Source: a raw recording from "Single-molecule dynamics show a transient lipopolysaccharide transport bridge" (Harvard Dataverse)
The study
The authors follow single dye-labelled subunits of the lipopolysaccharide (LPS) transport machine (LptA to LptE), which carries LPS from inner to outer membrane, in bacteria (inferred to be live Escherichia coli) by TIRF, which lights only the cell side next to the coverslip.

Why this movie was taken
It is one of many recordings comparing cells with arabinose-inducible extra wild-type LptC, induced or uninduced; this one is induced (concentration unknown). Yellow to white: labelled LptC, the inner-membrane-anchored subunit (tag and dye unknown; whether the extra copy is labelled is not stated). Blue: cell bodies from one inverted phase-contrast still taken about 30 s earlier and repeated in every frame, so it cannot show change and may be offset. 150 frames, 0.10 s apart, 0 to 15.2 s, the start of a 51 s recording; no stimulus recorded. Crop 30.7 µm wide, 0.080 µm per pixel. Smoothed, static background subtracted, fixed contrast; brightest objects saturate; no bleach or drift correction. Spots can vanish by bleaching, blinking or leaving the lit zone; some may be dye on glass. Brightness and spot counts cannot be compared between movies.

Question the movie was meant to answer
How do labelled LptC molecules behave over seconds when extra LptC is induced, compared with uninduced cells?

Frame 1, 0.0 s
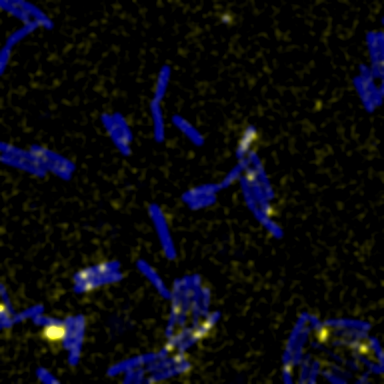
Each rod-shaped cell, probably E. coli, moves newly made LPS from its inner to its outer membrane. In work elsewhere, the ATP-driven LptB2FG transporter extracts LPS and passes it to the periplasmic domain of LptC, then along LptA to LptD and LptE, which place it in the outer leaflet. LptC is held by a single membrane helix that can pack against LptF and LptG, so it could exist in several states: free in the inner membrane, bound to the transporter, or locked into a bridge spanning both membranes. A free molecule should wander, while a bridged one should be nearly immobile. Extra LptC may compete for limited transporter sites and leave more labelled LptC free, if the extra copy is unlabelled.

Labelled LptC is sparse now. Separate spots sit on a short pair of cells and within the crowded microcolonies, signal stretches along one cell end in the central cluster, and many cells show none. That stretch could be one molecule moving during the exposure or several neighbours. Isolated spots on bare glass are probably stray dye, and the saturated patch beside one cell may be an aggregate. A single frame cannot separate bound from mobile LptC.

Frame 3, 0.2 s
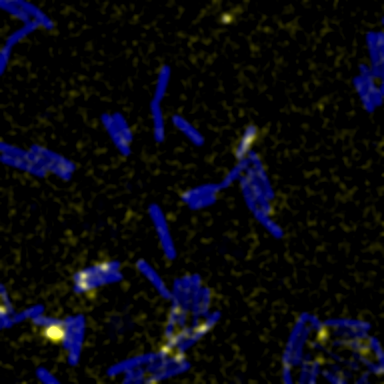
LptC seems to be in more than one state of motion, even over 0.2 s. In the short pair of cells, one molecule near the end of the upper cell holds its place within about 0.1 µm, as expected if it is tethered to a transporter or bridge. The spot in the lower cell barely moves at first, then shifts about 0.4 µm toward the pole in the last 0.1 s. If it is the same molecule, that step fits LptC diffusing freely on its single helix, at very roughly a few tenths of a µm²/s. One step cannot exclude a second molecule appearing as the first vanishes.

In the rod at the top of the central chain, LptC signal stays smeared along the cell and changes shape each frame, probably from molecules moving during the exposure. Two spots in the cells below it nearly disappear, one after the other; bleaching, blinking or moving off would look alike. The persistent saturated patch still looks like an aggregate.

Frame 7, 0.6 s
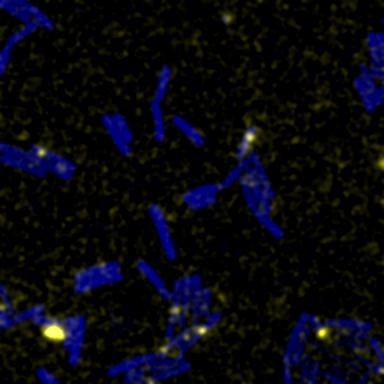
The labelled LptC molecules in the short pair of cells are slow while visible, then go dark one after another. All three spots are present at 0.3 s. The one partway along the upper cell holds its place, and the lower-cell spot stays near its pole, moving at most about 0.25 µm in 0.2 s. Both fade by 0.5 s. The spot at the upper cell's end drifts about 0.3 µm before vanishing at 0.6 s. Disappearing nearly where they stood probably reflects bleaching or blinking more than escape, and says nothing about LptC unbinding.

The lower-cell spot's earlier 0.4 µm step now looks like weaker evidence of free diffusion, since no comparable step followed. Tethering to the transporter or a bridge is possible, but these tracks are too short to exclude slow diffusion.

Elsewhere, a bright LptC spot in the ring-like microcolony barely moves for 0.4 s, a better candidate for a bound molecule. Another spot appears in the leftmost cell cluster, perhaps a dye recovering from blinking or LptC entering the lit zone. In the top rod of the central chain, signal gathers toward the outer end but still smears along the cell.

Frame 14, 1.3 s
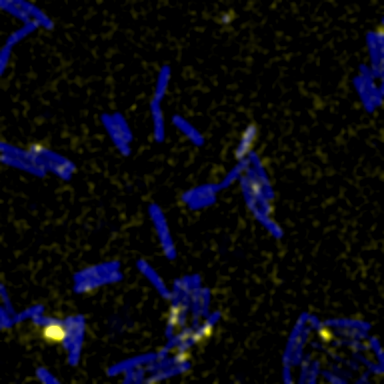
Labelled LptC now separates more clearly into mobile and nearly stationary behaviour. In the top rod of the central chain, the signal breaks up and stretches inward from 0.8 s, though the outer half stays brightest until 1.0 s; from 1.1 s it lies dimly along most of the cell. This suits several LptC molecules diffusing on their membrane helices, with some bleaching as they spread.

In the cluster just below, a molecule becomes visible at 0.8 s and is still near the same place at 1.3 s, apart from a dim flicker at 1.1 s. It is probably tethered to a transporter or bridge. The ring microcolony's LptC strays only about 0.2 µm through 1.2 s, no more than dye fixed on the glass appears to, so it is the stillest candidate so far for a tethered molecule, unless it is stuck dye.

In the leftmost cluster, LptC pauses until 0.8 s, then works about 0.6 µm along in small steps by 1.2 s, visible in every frame. That continuous path favours one molecule moving, perhaps after release, over a second one lighting up. The short pair's lower cell lights up at 1.0 s and dims to about half by 1.2 s, consistent with blinking or a new arrival.

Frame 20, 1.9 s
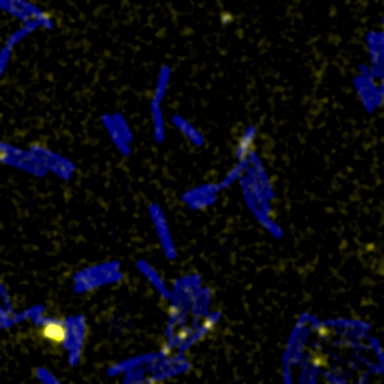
The lower central microcolony now shows LptC held in place and LptC on the move side by side. Along its left edge, two spots about 0.7 µm apart give way to one very bright spot at 1.5 s, which dims and then stays within roughly 0.2 µm until 1.9 s. Two molecules probably overlapped briefly before one went dark, and the survivor may be tethered to a transporter or bridge. On the opposite side, LptC smears along its cell and shifts about 0.6 µm toward the pole by 1.6 s, as expected of slow or intermittent diffusion on its helix.

The ring microcolony's spot keeps its place while dimming in steps from 1.3 to 1.8 s, no more than flicker of a single dye could explain. A second LptC 2.3 µm away, already seen there between 0.3 and 1.0 s alongside the first, lights up again at 1.4 s. It is a different molecule from the first, and its return near the same place suggests a blinking dye on confined LptC or a site occupied again.

The tethered candidate below the top rod vanishes after 1.3 s, capping its observed dwell at about 0.5 s without showing unbinding. Inside the top rod, LptC remains smeared and mobile.

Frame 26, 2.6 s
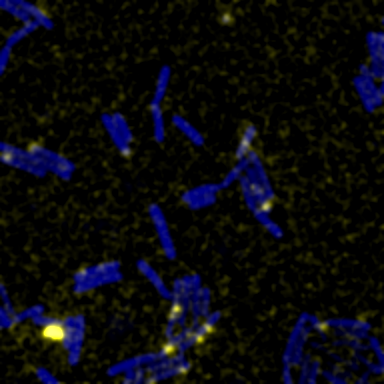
LptC again splits into held and wandering molecules, now most clearly in the lower central microcolony. In the cell along its right side, one LptC stays within about 0.4 µm of its starting place for the whole 0.7 s. A second lights up roughly 0.8 µm away at 2.3 s and barely moves through 2.6 s; a third nearby is still visible when it appears, so that one did not simply jump there. Such local confinement fits tethering to the transporter or a bridge, though slow diffusion remains possible.

Along the left edge, LptC stretches along its cell at 2.3–2.4 s, then looks compact again. This weakens a purely static, bridge-bound reading there and suggests intermittent mobility or overlapping molecules. In the top rod, LptC gathers briefly at 2.2 s and smears out again, as a mobile pool would.

LptC also lights up where two slender rods meet and lingers about 0.4 s before fading, too little to imply enrichment at a division site. The ring microcolony's lower spot is lost after 2.2 s, perhaps by bleaching.

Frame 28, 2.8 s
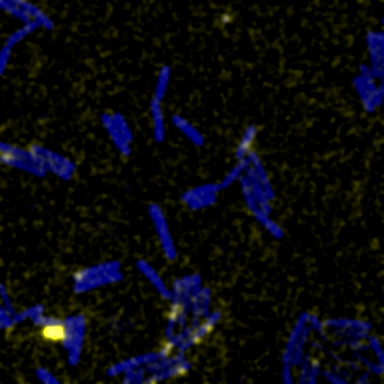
Two LptC molecules along the left edge of the lower central microcolony now resolve. One compact spot becomes two about 0.9 µm apart at 2.7 s, then a continuous streak at 2.8 s. This favours overlapping molecules as one reason for that edge's earlier shape changes, and the streak suggests at least one is moving on its membrane helix.

The right-side pair stays confined, each within about 0.3 µm while dimming, and LptC at the end of the lowest row of cells keeps its place within about 0.15 µm. These are probably bound to the transporter or a bridge, though 0.2 s is short. Near that row's upper side, LptC that was compact until 2.7 s stretches at 2.8 s; the putative aggregate stays compact, so loss of focus is a poor explanation. Release or slow diffusion are both possible.

LptC in the central chain below the top rod dims in place and is gone by 2.8 s, more like dye loss than escape. In the top rod, LptC remains smeared and mobile.

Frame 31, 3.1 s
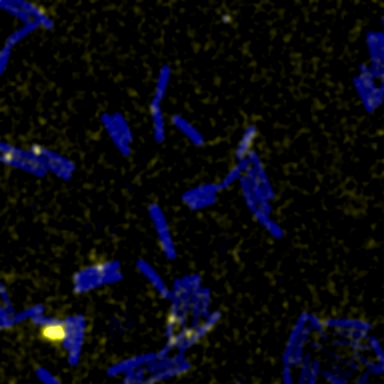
Two LptC molecules in the leftmost cluster behave as if held. The lower one stays within about 0.2 µm from 2.8 to 3.1 s and dims only briefly at 2.9 s, as dye flicker would. The upper one is dim at 2.8 s, appears about 0.3 µm away at 2.9 s, then stays within 0.15 µm. Tethering to the transporter or a bridge is plausible, though 0.3 s is short.

Along the left edge of the lower central microcolony, LptC stays stretched through 2.9 s, then becomes compact at 3.0 s and holds there at 3.1 s. The compact spot lies within about 0.3 µm of the lower of the two molecules that had already separated, so the upper one most likely went dark; capture after diffusion is not needed. On the opposite side, both confined spots are still near their places at 3.0 s. By 3.1 s one is lost, while the other only dims in place. The LptC at the lowest row's end also fades in place, probably by bleaching.

In the small block formed by the short pair of cells, LptC at one end is almost gone by 2.9 s and another appears about 1.8 µm away from 3.0 s, probably a different molecule. The top rod's LptC remains smeared.

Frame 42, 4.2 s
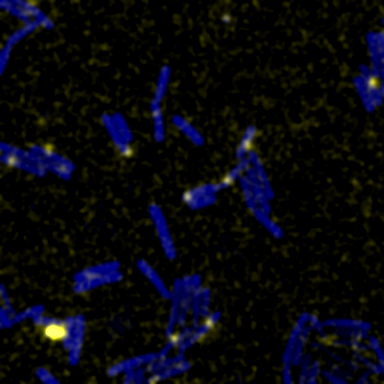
Between fixed and freely wandering LptC, a slow, creeping behaviour now shows. In the small block of cells, LptC near one end at 3.5 s shifts inward in small steps, about 0.9 µm in all by 4.2 s, dimming and spreading as it goes. A molecule along the right-hand arm of the lower central microcolony likewise works about 0.8 µm toward the arm's tip. Both suit slow diffusion on the membrane helix, perhaps bound to the larger transporter, since a bridge spanning both membranes should hold tighter.

The upper LptC in the leftmost cluster shifts about 0.6 µm by 3.7 s and reappears farther along at 4.2 s, so my earlier reading of it as held now looks weaker; the other strays less, about 0.5 µm.

LptC that lights up in the right-edge cluster by 3.7 s stays within about 0.3 µm for 0.5 s, a better tethered candidate. Where the two slender rods meet, LptC is lit again from 3.5 to 4.2 s, about 0.7 µm from its earlier site; a returning or second molecule would both fit. In the top rod, LptC gathers toward the inner half, still smeared.

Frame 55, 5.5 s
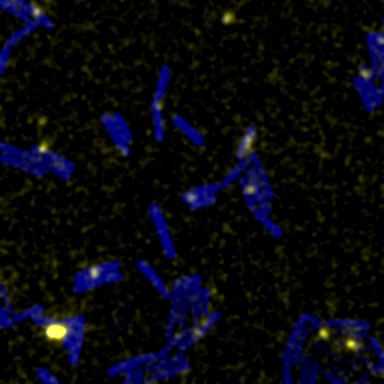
LptC at the neck of the slender lower rod in the central chain is now one of the better held candidates: it stays within about 0.4 µm from 4.4 to 5.4 s, going dark at 4.7–4.8 s and returning in place, as a blinking dye on a tethered molecule would. At 5.4 s it is fading while another LptC lights up about 2.5 µm away; both are visible at once, so they are different molecules.

In the small block of cells, a dim LptC flickers around one place from 4.3 s, then sharpens there by 5.1 s and barely moves for 0.4 s. It may have slowed enough to give a sharp spot, perhaps by capture at a transporter or bridge, but a brightening dye or a new molecule would look the same.

Two spots show along the microcolony's right-hand arm at 4.6 s, about 1.3 µm apart. The second first lights up at 4.2–4.3 s, after the creeping molecule had nearly reached the tip, so that creep still reads best as one molecule's. Inside the ring, two LptC spots hold until 5.3 s, then shift roughly 0.3–0.4 µm, suggesting loose confinement. LptC is lit again where the two slender rods meet for much of 4.6–5.5 s. The top rod's pool remains smeared.

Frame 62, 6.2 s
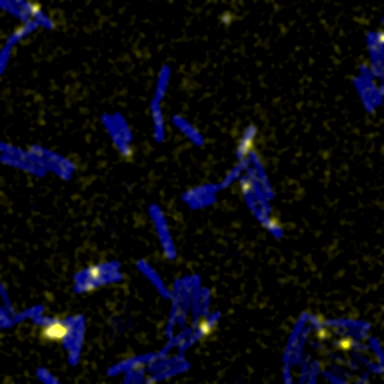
LptC alternates between holding and wandering, and sites that went dark are lighting up again. At the neck of the slender lower rod in the central chain, LptC returns at 5.8 s and stays within about 0.3 µm through 6.2 s. It may be the earlier tethered molecule after a longer dark spell, or a new arrival. The molecule higher in that cluster, already lit at 5.5 s, strays only about 0.4 µm in 0.7 s. In the small block, LptC dims at 5.7–5.9 s while shifting about 0.5 µm to the side, then brightens back near its old place; that suits a loosely confined molecule, or two neighbours taking turns, better than one fixed molecule blinking. Another shows about 1.2 µm away, toward the neighbouring cell.

Along the microcolony's right-hand arm, LptC is stretched at 5.7 and 6.0 s but compact and very bright at 6.1–6.2 s. Mobile molecules may have met, or one may have paused, perhaps at a transporter.

The ring's brighter LptC almost vanishes at 5.7 s and returns within about 0.4 µm, supporting loose confinement. The top rod's mobile pool leans toward its inner half.

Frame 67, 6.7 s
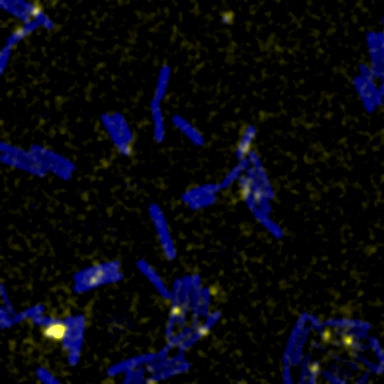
A slow approach joins the held behaviour. In the small block of cells, one LptC stays within about 0.4 µm until 6.5 s, while the other creeps roughly 0.7 µm toward it from 6.2 to 6.5 s, narrowing the gap from 1.3 to 1.0 µm. By 6.7 s both have dimmed into one streak. The second molecule was therefore already moving before the streak formed, as slow diffusion on the membrane helix would give, rather than two tethers loosening together. They may also sit in neighbouring cells and never meet.

At the neck of the slender lower rod, LptC stays within about 0.2 µm while fading after 6.3 s and is gone at 6.5 s, so it probably bleached or blinked while still held. On the microcolony's right-hand arm, the very bright spot dims by 6.4 s, but LptC remains within about 0.5 µm, favouring overlapping molecules with one lost and the survivor confined.

In the ring, two LptC spots creep about 0.4 µm. A third, lit there until 6.1 s, relights at 6.3 s, shifts 0.4 µm at 6.5 s, then pauses, suggesting intermittent mobility. The top rod's pool dims but stays smeared.

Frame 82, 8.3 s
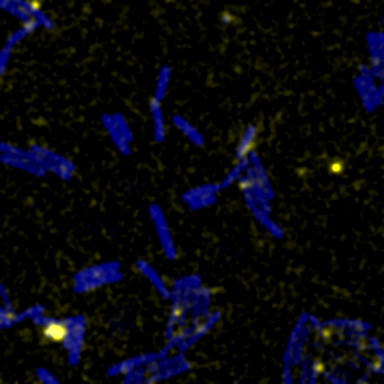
LptC is mostly held over this interval, with dimmer spells that end close to where they began. In the central chain, the smeared LptC resolves by 6.8–6.9 s into two molecules about 1 µm apart; one stays within roughly 0.3 µm through 7.5 s, while the other, on the side away from the rod that joins the chain from above, strays about 0.5 µm and fades by 7.8 s. The first then shifts about 0.5 µm toward that joining rod, dims to about half around 7.9–8.1 s and brightens in place by 8.3 s. A flickering dye on loosely tethered LptC or slow drift would both fit.

In the small block, the streak shrinks to one compact spot that stays within about 0.5 µm from 6.8 to 8.2 s, at the place of the lower of the two earlier molecules. That one evidently stayed while its partner dimmed, so release and recapture are not needed. At the left edge of the lower microcolony, bright LptC keeps within about 0.3 µm from 6.7 to 7.4 s, one of the best tethered candidates here; it stretches at 7.5 s, dims, then returns near its old site. The ring's LptC stays loosely confined, while the top rod's remains smeared. The bright arrival on bare glass is probably stray dye.

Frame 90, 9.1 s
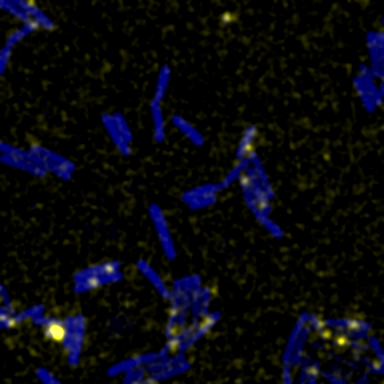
One LptC in the central chain keeps creeping rather than holding. It stays lit for the whole 0.8 s, brightens around 8.7–8.8 s and strays about 0.5 µm toward the rod that joins the chain from above, which puts it about 0.9 µm from where it sat at 7.5 s. Such a slow, steady displacement fits LptC carried on a mobile transporter, or diffusing slowly, better than a rigid bridge. A second lights up about 2.4 µm away at 9.1 s, too far to be the same molecule. At the ring's right side, another LptC stays within about 0.4 µm, a tethered candidate, while more appear along the upper part.

In the small block, two LptC spots light up by 8.8 s, about 1.2 µm apart, and stand 1.7 µm apart by 9.1 s, so at least one is moving and neither can yet be called bound. Beside the microcolony's right-hand arm, LptC lights up about 1.1 µm from the arm's molecule at 8.5–8.6 s; both are visible together, so this is a neighbour and not a jump. The top rod's pool leans inward, still smeared.

A stationary spot on glass flickers in place, so similar dark spells in cells need not mean unbinding.

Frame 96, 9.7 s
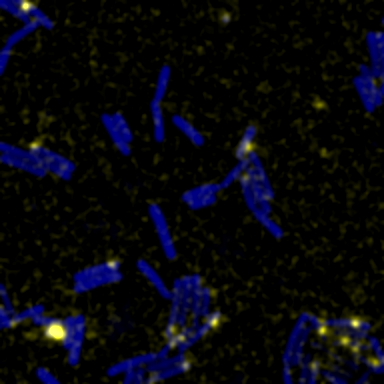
LptC's tethered population is clearer, alongside molecules that drift. In the small block, one of the two spots stays put until 9.3 s, halves at 9.4 s and is gone by 9.5 s, while the other stays within about 0.4 µm through 9.7 s. My caution about calling them bound can ease for the survivor, which is probably anchored to the transporter or a bridge. The quick loss of its partner fits bleaching or blinking better than gradual escape.

In the ring, the brightest LptC keeps within about 0.3 µm until 9.6 s. Two neighbours about 1 µm apart draw together by 9.3 s and leave one compact spot by 9.5 s, so at least one was probably mobile before the other went dark.

The central chain's lower LptC dims, returns and creeps about 0.6 µm away from the slender lower rod, then is nearly gone by 9.7 s, which favours slow diffusion there. The higher molecule, creeping until 9.1 s, now keeps within about 0.4 µm as it dims. The top rod's pool gathers in its inner half.

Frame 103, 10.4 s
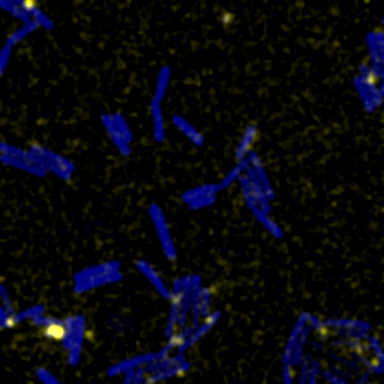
Held and wandering LptC lie close together inside the ring microcolony. At its upper-left corner, one LptC stays within about 0.3 µm for the whole 0.7 s, among the best candidates yet for tethering to the transporter or a bridge. The bright one farther along that side holds through 9.9 s, blurs and is lost by 10.2 s. An interior spot shifts about 0.4 µm and peaks at 9.9 s; the diffuse streak that follows contains two spots about 1 µm apart from 10.0 s, and the second was already faintly visible at 9.7 s. Overlapping molecules explain it better than release onto the membrane helix.

On the lower microcolony's right-hand arm, LptC keeps within about 0.5 µm, while LptC at the end of the lowest row creeps roughly 0.6 µm, suggesting slow diffusion. The small block's survivor holds until 9.9 s, then fades near its place, probably by bleaching.

LptC lights up in the right-edge cluster at 10.3 s. The top rod's pool dims and spreads outward again by 10.4 s, so its inner-half gathering is intermittent.

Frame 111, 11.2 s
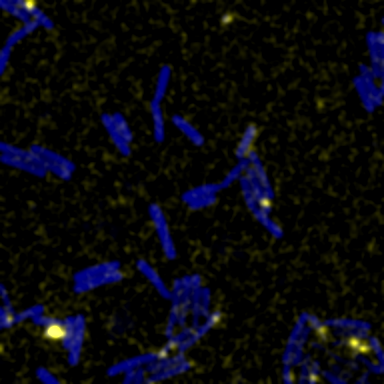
LptC's most persistent hold lasts longer: the corner of the ring at upper left stays lit, with LptC within about 0.3 µm through 11.2 s. Signal there has hardly gone dark since about 4.9 s, although two molecules were seen drawing together at 9.1–9.4 s, so the 1.5 s since 9.7 s is the safer dwell for one. Tethering to the transporter or a bridge becomes more convincing there, and a lasting transport site occupied in turn would also fit.

Inside the ring, the lower of the two molecules in the earlier streak brightens at 10.7 s, and both stand clear about 1 µm apart from 10.8 s. Each wanders only about 0.4 µm, which supports overlapping, loosely confined molecules. In the cells beyond the saturated patch, another bright LptC stays within about 0.5 µm for the whole 0.8 s.

In the central chain's lower cells, LptC lights up by 10.7 s, brightens and keeps within about 0.3 µm for 0.5 s, another held candidate; a neighbour shows clearly at 10.8 s and is then lost.

The lowest row's LptC reverses, working about 1 µm back along its cell, and dims sharply at 11.1 s without vanishing; wandering both ways is what diffusion would give. In the top rod, the pool gathers inward by 10.7 s, then spreads along the cell again, still mobile.

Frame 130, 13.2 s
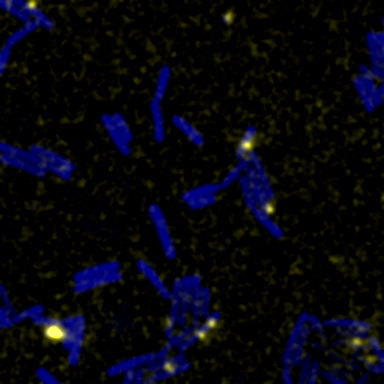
LptC's longest hold pauses: at the ring's upper-left corner it stays within about 0.4 µm until 12.2 s, brightens at 12.3 s, drifts no more than about 0.5 µm while dimming by 12.9 s, and is dark at 13.2 s. If it is one molecule since 9.7 s, its dwell reaches roughly 3 s. That supports tethering to the transporter or a bridge, but fading near its place reveals nothing about unbinding. Inside the ring, two LptC spots give way to one compact spot by 12.2 s, which stays within about 0.4 µm, loosely confined, while another LptC lights up along the upper side.

The held candidate in the central chain's lower cells moves after all: it dims and shifts about 0.8 µm toward the slender lower rod by 11.6 s, pauses there and goes dark after 11.8 s. LptC lights up at 13.0 s within about 0.3 µm of that last position. Creep, then a blinking dye on a molecule now held would fit, as would a new arrival.

The top rod's pool spreads at 12.5 s, then forms a bright inner-half focus at 13.0–13.2 s, close to where it gathered at 2.2, 6.2 and 9.7 s. A favoured site along the rod, overlapping molecules or a dye relighting are all possible.

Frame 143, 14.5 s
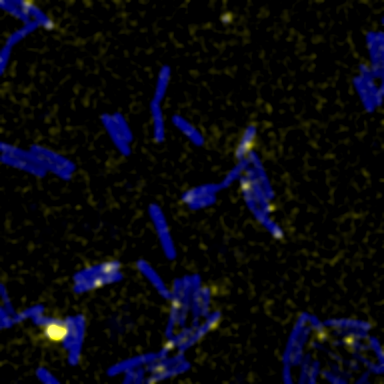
LptC is mostly held over this interval, with dark spells that end in place. In the central chain's lower cells, the relit molecule stays within about 0.4 µm, disappears at 13.8–13.9 s, then returns dimmer near the same spot from 14.0 to 14.5 s. This second relighting in place strengthens the reading of a blinking dye on LptC tethered to the transporter or a bridge. Another molecule lights up about 2 µm away, at the cell end, by 14.3 s.

In the small block, LptC visible from 13.3 s keeps within about 0.5 µm for most of 1.1 s. A second flickers dimly in the neighbouring cell from 13.7 s and is bright by 14.2 s, between 1.4 and 1.9 µm away. At the ring's upper-left corner, LptC is lit again by 13.8 s near its earlier place and holds within about 0.2 µm, which makes a lasting site or a blinking dye more likely there; its brighter neighbour strays about 0.5 µm, more loosely confined.

The top rod's focus has spread out again by 13.4 s and another forms in the inner half by 14.5 s, so its pool still looks mobile.

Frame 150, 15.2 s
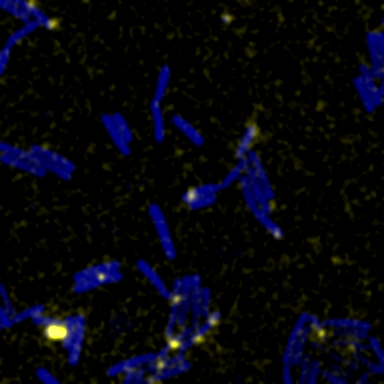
LptC ends this stretch as it began, with held molecules next to a mobile pool. The molecule at the far end of the central chain's lower cells stays within about 0.2 µm throughout, as still as dye fixed on glass and a good candidate for tethering to the transporter or a bridge, though a cell pole could also confine it. The relit molecule just above it also keeps its place, dimly. A third, nearest the rod that joins the chain from above, brightens at 14.7 s without moving and is gone at 14.9 s, more like dye loss than escape.

In the small block, one LptC dims from 15.0 s and is lost by 15.2 s while the other creeps about 0.5 µm. At the lower microcolony's lower-left corner, LptC brightens at 14.7 s, probably a second molecule or a relit dye, and stays within 0.4 µm.

The top rod's inner focus disperses by 14.9 s and signal gathers near the outer end by 15.2 s, so that pool remains mobile.

Induced cells thus show held, creeping and mobile LptC; whether induction shifts the balance needs the uninduced recordings.

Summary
LptC receives LPS from the inner-membrane transporter LptB2FG and passes it to LptA in a bridge to the outer membrane; this is known from other work, as is the docking of its single helix between LptF and LptG [PMC6744409]. LptC should wander when free and hold still when bridged; elsewhere an inner-membrane protein, TolA, loses its mobility when linked to the outer membrane [PMC5852019]. The movie shows labelled LptC behaving in several ways side by side, with no directional change over 15 s. A few molecules are as still as dye on glass: one in the ring microcolony stays within about 0.2 µm from 0.0 to 1.2 s, and one at the end of the central chain does so from 14.3 to 15.2 s. Most visible spots are looser. One in the central chain, lit from 5.4 to 10.1 s, strays only about 0.6 µm until 7.7 s, then creeps about 1 µm in the next 2 s; LptC in the small block shifts 0.9 µm from 3.5 to 4.2 s. In the top rod, LptC stays smeared, gathering and dispersing until 15.2 s, as a mobile pool would. Many molecules go dark near where they stood and some relight there, so blinking or bleaching ended many tracks and the observed dwells are not bound lifetimes.

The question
This movie answers partly. Among 98 tracked in-cell spots lasting 0.4 s or more, the median displacement in 0.3 s is 0.25 µm, against 0.10 µm for fixed spots. Only about a tenth move less than 0.15 µm, as most fixed spots do, and about a third move more than 0.3 µm. A free single-helix protein diffusing at 0.4 µm²/s, measured elsewhere [PMC4276291], would cover roughly 0.7 µm, so most trackable LptC is slower than free but not rigidly fixed. It may be on the transporter or a bridge, or only diffusing slowly; the movie cannot say which. Two other induced recordings give 0.24 and 0.27 µm, and two uninduced ones 0.25 and 0.24 µm, so induction makes no visible difference to these slower spots. This does not show that induction has no effect: each uninduced recording gave only 32–36 tracks, fast LptC blurs and is missed, and the result depends on whether the extra copy is labelled.

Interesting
1. LptC differs strongly between cells: the top rod keeps a smeared pool throughout, while several lone rods rarely show a clear spot. One uninduced recording also has a single rod crowded with signal, so uneven induction is not needed to explain it; uneven labelling or a damaged cell would do. The difference is fairly certain, its cause is not. Add a viability dye and measure signal per cell with and without arabinose.

2. LptC keeps returning to similar places. The ring's upper-left corner is lit from 0.0 to 2.4 s, almost without a break from 4.9 to 12.9 s, and again by 13.8 s. The signal there wanders more than dye on glass, and two molecules seem to share the corner at 9.1–9.4 s, so one stuck dye is unlikely; lasting transport sites or crowded neighbours remain. The top rod's inner half also gathers signal repeatedly. Confidence is low to moderate. Map localisations over the full 51 s, compare with fixed cells, and co-image LptD.

3. LptC may have an intermediate, creeping state, perhaps LptC on a transporter without a bridge. Confidence is moderate for the slow motion, low for its cause, because swapped or overlapping molecules look similar. Track sparser labels and compare LptA-depleted cells with LptC carrying a foreign helix, since LptC lacking its own helix still supports growth [PMC4986956].

